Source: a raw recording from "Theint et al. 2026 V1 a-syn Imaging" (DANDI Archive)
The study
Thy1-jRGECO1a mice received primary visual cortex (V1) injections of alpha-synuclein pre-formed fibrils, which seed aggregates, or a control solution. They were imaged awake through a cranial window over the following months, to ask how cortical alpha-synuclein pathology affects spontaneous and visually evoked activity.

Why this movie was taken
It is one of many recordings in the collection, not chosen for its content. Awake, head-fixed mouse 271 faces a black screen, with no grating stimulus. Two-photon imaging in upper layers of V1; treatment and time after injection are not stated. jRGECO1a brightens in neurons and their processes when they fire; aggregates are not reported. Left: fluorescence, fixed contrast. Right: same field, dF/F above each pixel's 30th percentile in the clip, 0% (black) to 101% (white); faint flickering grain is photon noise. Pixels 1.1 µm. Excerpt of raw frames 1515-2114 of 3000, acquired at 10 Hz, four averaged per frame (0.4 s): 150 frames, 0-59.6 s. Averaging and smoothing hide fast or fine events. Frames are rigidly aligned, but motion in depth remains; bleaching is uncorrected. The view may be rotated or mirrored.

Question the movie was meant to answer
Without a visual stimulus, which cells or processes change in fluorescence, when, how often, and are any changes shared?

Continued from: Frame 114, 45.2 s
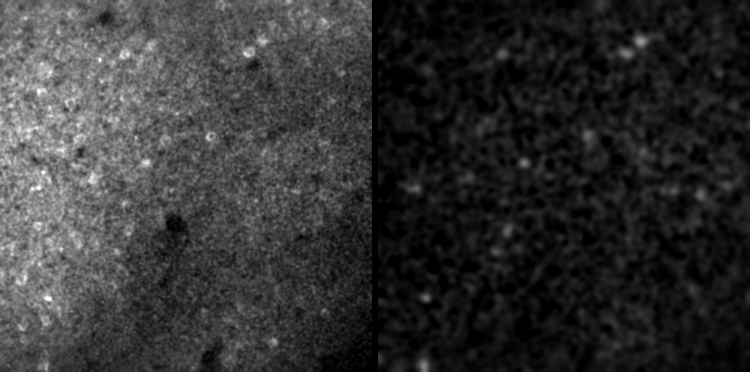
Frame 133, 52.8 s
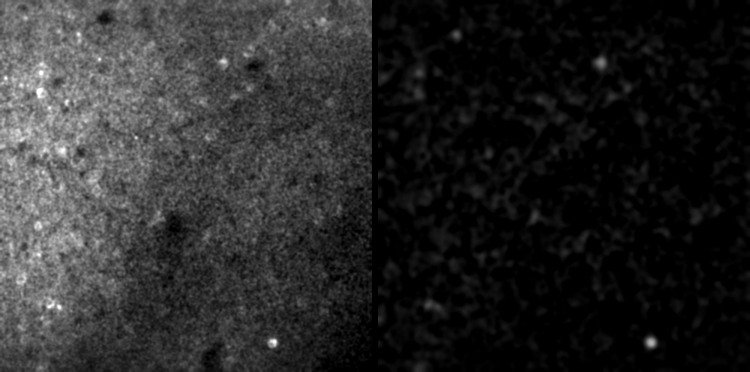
The network drops back to sparse, sequential firing after the 45.2 s neuropil rise, and the clearest sustained activity comes from the neuron beyond the lowest probable vessel. Its soma is a dim ring in place at 45.2 and 48.8 s, rises strongly by 51.6 s, peaks at 52.4 s and is filled and still bright at 52.8 s. Persistence over at least 1.2 s means prolonged or repeated spiking.

Of the adjacent pair at 45.2 s, one cell has stopped by 45.6 s and the other by 46.0–46.4 s, so their bursts ended separately. Another soma, beside the dense region, peaks at 45.6 s and fades over the next two bins. Near the same upper gap, the neuron that led the 34.0 s group fires again, rising at 52.0 s and peaking at 52.4 s together with the neuron beyond the lowest vessel. Two such distant cells could share an input, or simply coincide.

The neuropil falls at 46.4 s, partly recovers on the dense side at 47.6 s, is raised broadly at 50.4 s and falls again by 51.6 s. Fluctuating drive fits. Dense-region somata bright at 47.6, 48.8 and 50.4 s are different cells, so there is no sustained shared recruitment.

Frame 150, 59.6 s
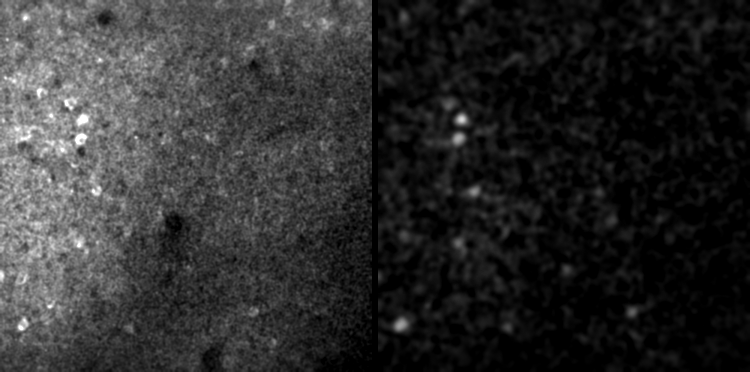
The network ends this clip still firing sparsely, with several small clusters. The neuron beyond the lowest probable vessel fires in repeated bursts: its soma brightens at 53.6 s, dims in place by 54.0 s, brightens strongly again at 55.2 s and is a weak remnant at 56.0 s.

An upper dense-region soma flashes to about double its baseline at 53.2 s and again at 56.8 s, then weakens in place to a near-baseline ring by 59.6 s. At 54.4 s a compact dense-region group and a separate cell above it rise together with a modest neuropil increase. At 56.0 s two widely separated somata peak while the neuropil is low. One builds over three bins, the other comes and goes from 54.8 s, and both fade in place by 57.2 s, so they are probably firing.

The neuropil is lowest at 57.2 s, about 6% below its usual level, then recovers, probably through returning drive. At 59.6 s a close dense-region pair and several scattered cells are raised. One of the pair was also raised at 53.2 and 56.4–57.2 s without its partner, so they are not tightly coupled. Shared input is possible, but the clip ends before their decay can test it.

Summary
Upper-layer V1 in this awake mouse goes through one shared event and otherwise fires sparsely. Spikes admit calcium, jRGECO1a brightens, and in Thy1 lines the signal halves in about 110–180 ms (PMC6181368), so short bursts disappear within a bin or two. Activity is low at 1.2–1.6 s and builds patchily by 4.0 s. At 6.4 s the neuropil steps up, and at 7.2 s it reaches 21% above its usual level, the highest in the clip. At 7.6 s many somata discharge together, the most widespread somatic rise. A second wave follows at 8.8–9.2 s and a weaker third at 10.0–10.4 s, recruiting many of the same cells. By 11.2–12.0 s the network is quiet. From then on cells mostly take turns, with small groups near 28, 34, 45, 54 and 56–57 s, and neuropil lows at 42.8 and 57.2 s. Vessel shadows keep their place and contrast. Resting rings lose about 15% of their contrast around the event, so slight movement or glare from bright neighbours is possible, but not a wholesale change of plane.

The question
The movie answers it in large part. Compact, soma-sized neurons show the large changes; neuropil changes are smaller and broader, and individual processes cannot be followed. About 36 profiles stand clearly above their surroundings at 7.6 s, against a typical four per bin after 12 s. The 7.6–10.4 s changes are shared: overlap exceeds what independent timing would give, and neuropil rises in step. After 12 s somatic overlap is no greater than independent timing predicts, although more cells still tend to be active when neuropil is high. Most later bursts last one or two bins; a few cells stay active for over a second. Some recur, notably the neuron beyond the lowest vessel, with about ten separate rises. Sub-bin timing is lost, and the cause of the shared event, such as arousal or movement, was not recorded. Nothing here can be assigned to alpha-synuclein.

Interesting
1. The same cells return in successive waves. Three widely separated neurons fire at 7.6 and again at 8.8–9.2 s, and a row of dense-region profiles does so too, with some joining at 10.0 s. A pulsing external drive or local reverberation could do this. Confidence in the recurrence is high, in either mechanism low. Recording pupil and running, with fast imaging over many such events, would separate them.

2. Neuropil leads the somatic peak: it surges at 7.2 s and most somata follow at 7.6 s. Incoming axons or subthreshold dendrites may be engaged before local spiking. Confidence is moderate for this one event and low for a general rule. Axon-targeted and soma-targeted indicators imaged faster, with a calcium-insensitive reference, would test it.

3. The most recurrent neuron, beyond the lowest vessel, fires before and repeatedly after the shared waves but shows no clear rise during them. Cells may differ in how strongly they follow the population. One event cannot show this; many events and longer recordings of the same cells would.

